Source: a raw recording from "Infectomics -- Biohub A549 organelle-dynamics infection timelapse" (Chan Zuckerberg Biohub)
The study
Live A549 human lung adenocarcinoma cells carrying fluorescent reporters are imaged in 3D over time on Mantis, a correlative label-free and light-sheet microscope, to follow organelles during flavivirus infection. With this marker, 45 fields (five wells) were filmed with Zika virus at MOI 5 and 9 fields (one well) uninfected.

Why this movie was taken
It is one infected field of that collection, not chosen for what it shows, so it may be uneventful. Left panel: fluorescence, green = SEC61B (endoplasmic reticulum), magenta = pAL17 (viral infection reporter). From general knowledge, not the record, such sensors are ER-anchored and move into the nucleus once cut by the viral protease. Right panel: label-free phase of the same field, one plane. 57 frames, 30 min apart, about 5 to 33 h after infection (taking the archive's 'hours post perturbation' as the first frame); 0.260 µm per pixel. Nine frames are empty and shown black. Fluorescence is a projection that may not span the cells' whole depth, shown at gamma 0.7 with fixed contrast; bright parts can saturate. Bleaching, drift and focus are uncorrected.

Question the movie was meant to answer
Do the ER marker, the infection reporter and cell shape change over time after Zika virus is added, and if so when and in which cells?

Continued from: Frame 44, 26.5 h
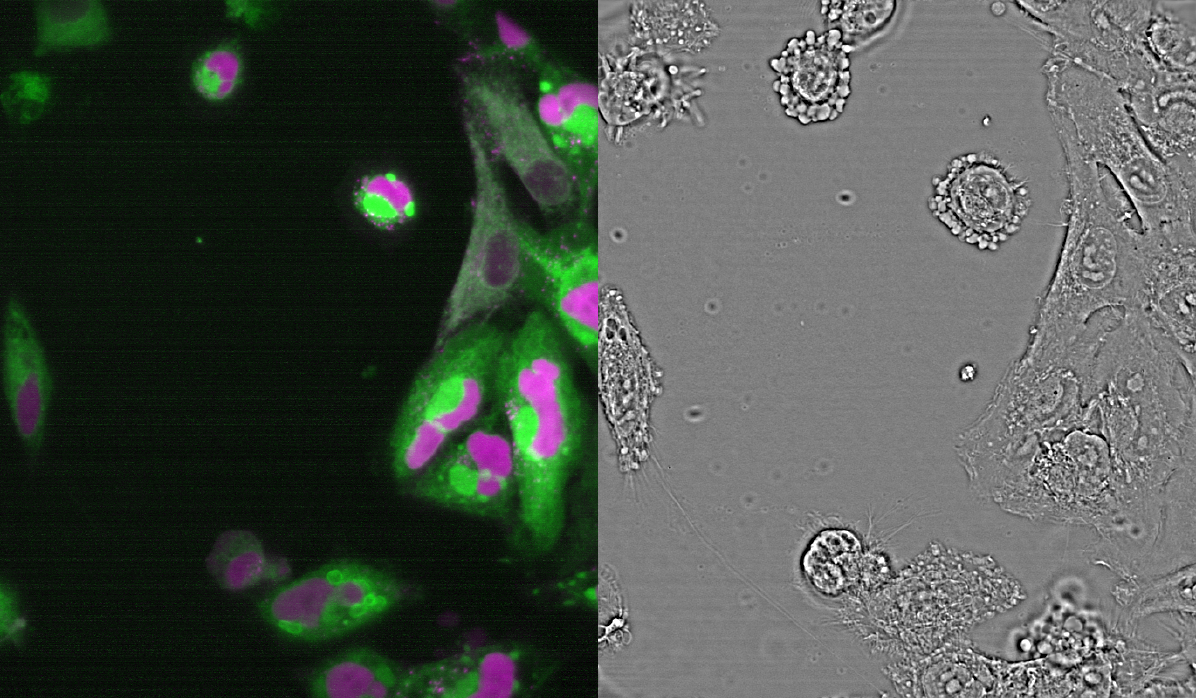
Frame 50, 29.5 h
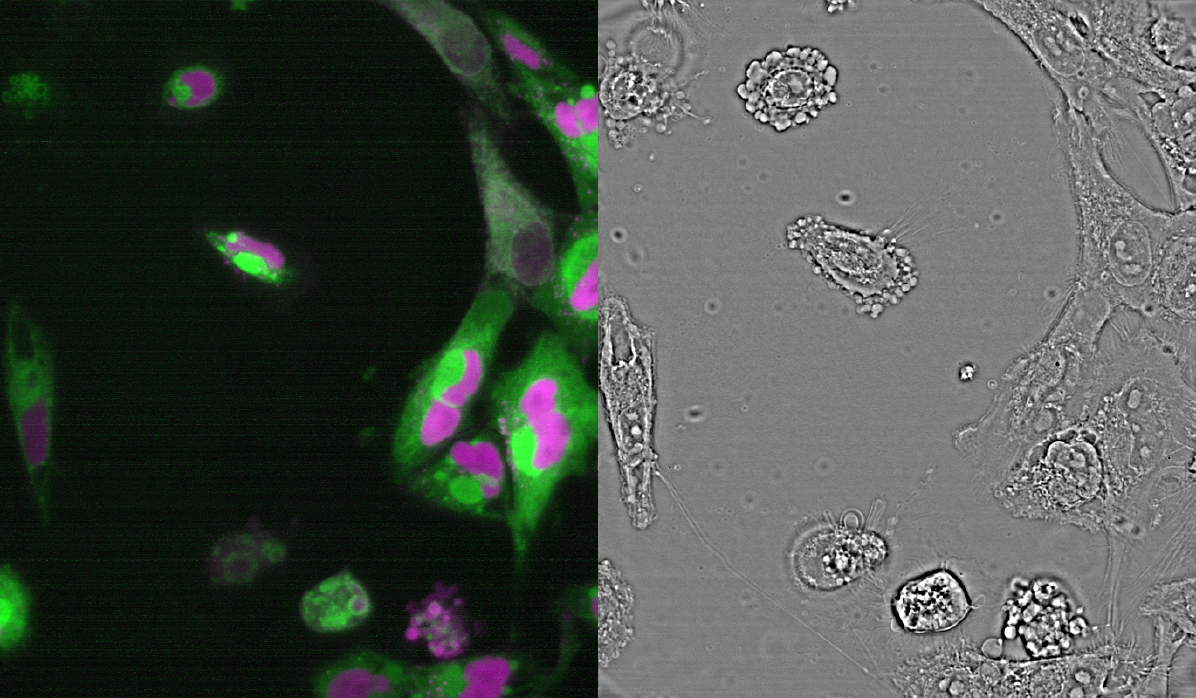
The right-edge infection candidate proves alive. It loses its blebs by 27.5 h, extends an ER mesh into a protrusion by 28.0 h and crawls away, then contracts and blebs again by 29.5 h. Its nucleus keeps pAL17 and its SEC61B mass persists, so some seven hours in a mostly blebbed state reflected contractility rather than death. The second bleb-ringed, reporter-positive cell stays blebbed and intact.

The lower-group cell with SEC61B loops collapses between 26.5 and 27.0 h, rounding, blebbing and losing nuclear pAL17 as its ER clumps. At 28.5 to 29.0 h it briefly pulls out into a short spindle, and a small SEC61B-ringed body with faint pAL17 appears, before it rounds again by 29.5 h. It forms no daughters and no full nucleus. Failing contraction in a dying cell is likeliest, but stalled mitosis with a partly re-formed nucleus remains possible. In its fragmented neighbour, pAL17 reappears in blebs from 27.0 h, so that reporter had not fully escaped, as an apoptotic breakup would allow. The vacuolated leader fades to a ghost, as lysis would produce.

The dim-nucleus daughters migrate apart with even ER, while the gap-edge cells survive with their ER masses and deformed nuclei. Remodelling therefore does not quickly commit cells to death; in A549 cells, one-sided clustering of Zika replication vesicles delays death pathways (PMC13288479).

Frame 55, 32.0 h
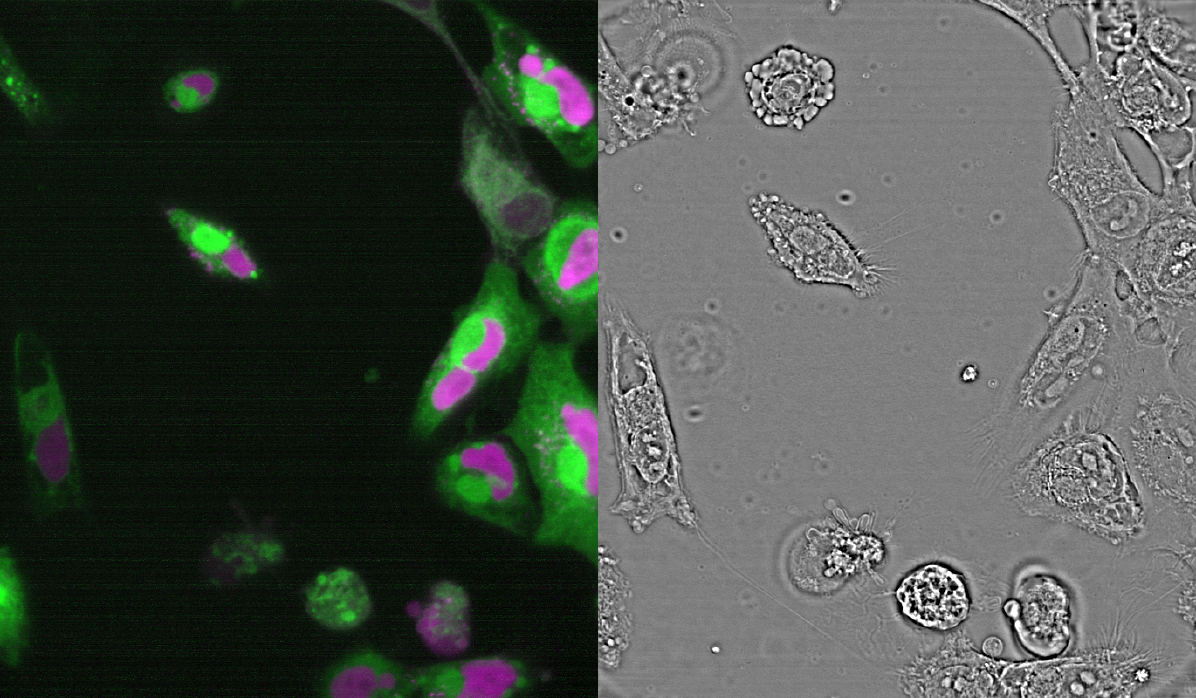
A reporter-positive cell at the upper right dies abruptly. Its bright nuclear pAL17 is largely lost between 29.5 and 30.0 h, and by 30.5 h it is a blebbing, granular body with only scattered reporter fragments, as apoptotic breakup would produce. The beaded-nucleus neighbour beside it keeps its SEC61B mass and spreads, so neighbouring cells with strong reporter do not share one fate.

The collapsed lower-group cell becomes a smooth, granular sphere by 30.5 h, and the small ringed pAL17 body seen at 29.5 h is gone. Five hours after collapse it has neither daughters nor a nucleus, which strengthens death over stalled mitosis. Its fragmented neighbour merges its many blebs into a smoother, swollen body by 31.0 h while pAL17 fades, probably secondary necrosis.

The motile cell sheds its blebs for a smooth leading edge at 30.0 h, then elongates and migrates away from its retraction fibres, with SEC61B mass and nucleus shifting from side by side to end to end. The gap-edge cells draw apart but keep their masses and indented nuclei. The dim-nucleus daughters remain motile with even ER.

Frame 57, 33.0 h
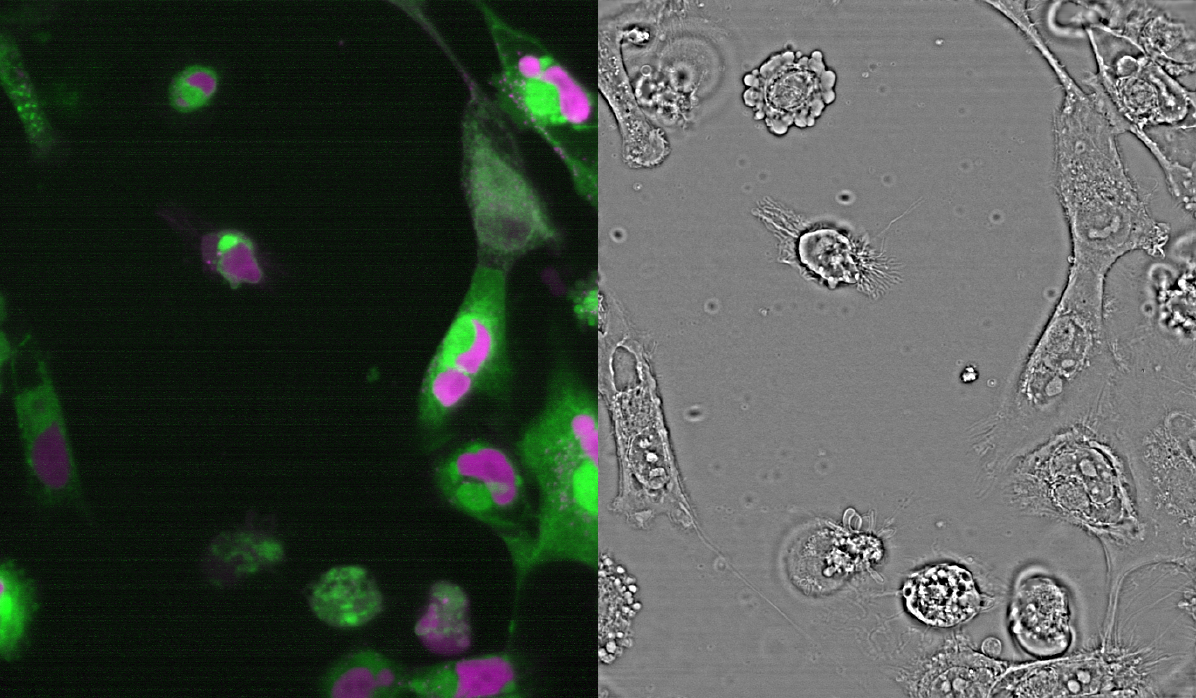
A right-edge cell with a strongly pAL17-positive nucleus dies abruptly. At 32.5 h it is still spread, with SEC61B-rich ER curved around that nucleus; by 33.0 h blebbing, granular debris with SEC61B clumps and a faint pAL17 fragment takes its place. Contraction, nuclear breakdown and reporter dispersal within 30 min fit apoptotic breakup. Nearby gap-edge cells keep their ER masses and deformed nuclei, so remodelling still does not predict when a cell will die.

The motile cell contracts by 32.5 h, and by 33.0 h lies compact between fans of fine processes, probably ruffles or retraction fibres. Faint pAL17 surrounds its retained nucleus, as soluble reporter in ER-poor protrusions or early leakage would give; earlier recoveries argue against assuming death.

Dim-nucleus cells remain spread with even ER. By the movie's end, ER masses, strong nuclear reporter and several deaths coexist. Uninfected cells reach this time without the masses or bright nuclei, so uneven infection is the best explanation for those two changes. Occasional uninfected cells also die, so viral killing of any one cell remains unproven.

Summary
Zika makes and cleaves its polyprotein at the ER and concentrates that membrane into perinuclear replication compartments (PMC10754076). SEC61B marks the ER. pAL17 probably starts ER-anchored and enters the nucleus once the viral protease cuts it.

At 5 h the cells are spread, with an extended ER network and dim or moderate nuclear pAL17, as in uninfected cells. Several divide between 6.5 and 10 h. From about 8.5 to 10 h nuclear pAL17 begins to climb in cluster cells; it is about one and a half times the 8.5 h level by 11 h and roughly double or more by 17.5 h, then levels off. SEC61B gathers into a transient mass in one cell at 12 to 13.5 h and into lasting bodies from about 15 h, and by 23.5 h compact masses indent or lobe many nuclei.

One migrating cell keeps even ER and a dim nucleus, then divides at about 25 h. From about 26 h several reporter-positive cells collapse, swell or fragment, while others survive to 33 h with their masses.

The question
Largely answered for the two markers. Nuclear pAL17 rises first (compare 8.5, 11.0 and 17.5 h), in the gap-edge cluster, parts of the lower group and the upper-right cell, close to the 8 h onset reported for a similar sensor with dengue (PMC9640912). SEC61B masses follow by hours (15.0, 17.5 and 23.5 h). In three uninfected fields of one well, two of them overlapping, nuclei only dim and compact SEC61B stays near 0.2% of cell area or less at 17.5 h, against about 2% here; an infected field from another well repeats both changes. pAL17 also fades from the ER in uninfected cells, but less: relative to SEC61B it ends near half there and near a fifth here, so cleavage is only part of that loss. Cell shape answers least. Blebbing was often reversible, nuclei can be lobed without infection, and a few uninfected cells also die. Most reporter-positive deaths come at 26.5 to 33 h, but viral killing is unproven without viral or death staining.

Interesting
1. SEC61B masses deform nuclei without quickly killing cells. One gap-edge nucleus grows a bud from 20.5 h and the cell survives to 33 h. The association is clear; pushing by the ER is a guess. In A549 cells one-sided clustering of Zika vesicles delays death (PMC13288479). Electron microscopy with NS3 or double-stranded RNA staining would separate replication membranes from stress-induced whorls, and lamin imaging would test envelope strain.

2. A blebbed, reporter-positive cell recovers. The right-edge cell blebs from 20.0 h, spreads briefly at 24.5 h, and crawls away by 28 h with its nuclear reporter and ER mass intact. Recovery is clear; the contractile cause is probable. ROCK inhibition with caspase and membrane-integrity dyes would test it.

3. A dim-nucleus cell among probable infected neighbours keeps even ER and divides. Its nuclear pAL17 never rises, as in uninfected cells. It may have escaped infection, restricted it or cut little reporter. The contrast is clear, its cause unknown. Viral RNA staining of the same cells, with interferon-response reporters, would distinguish these.

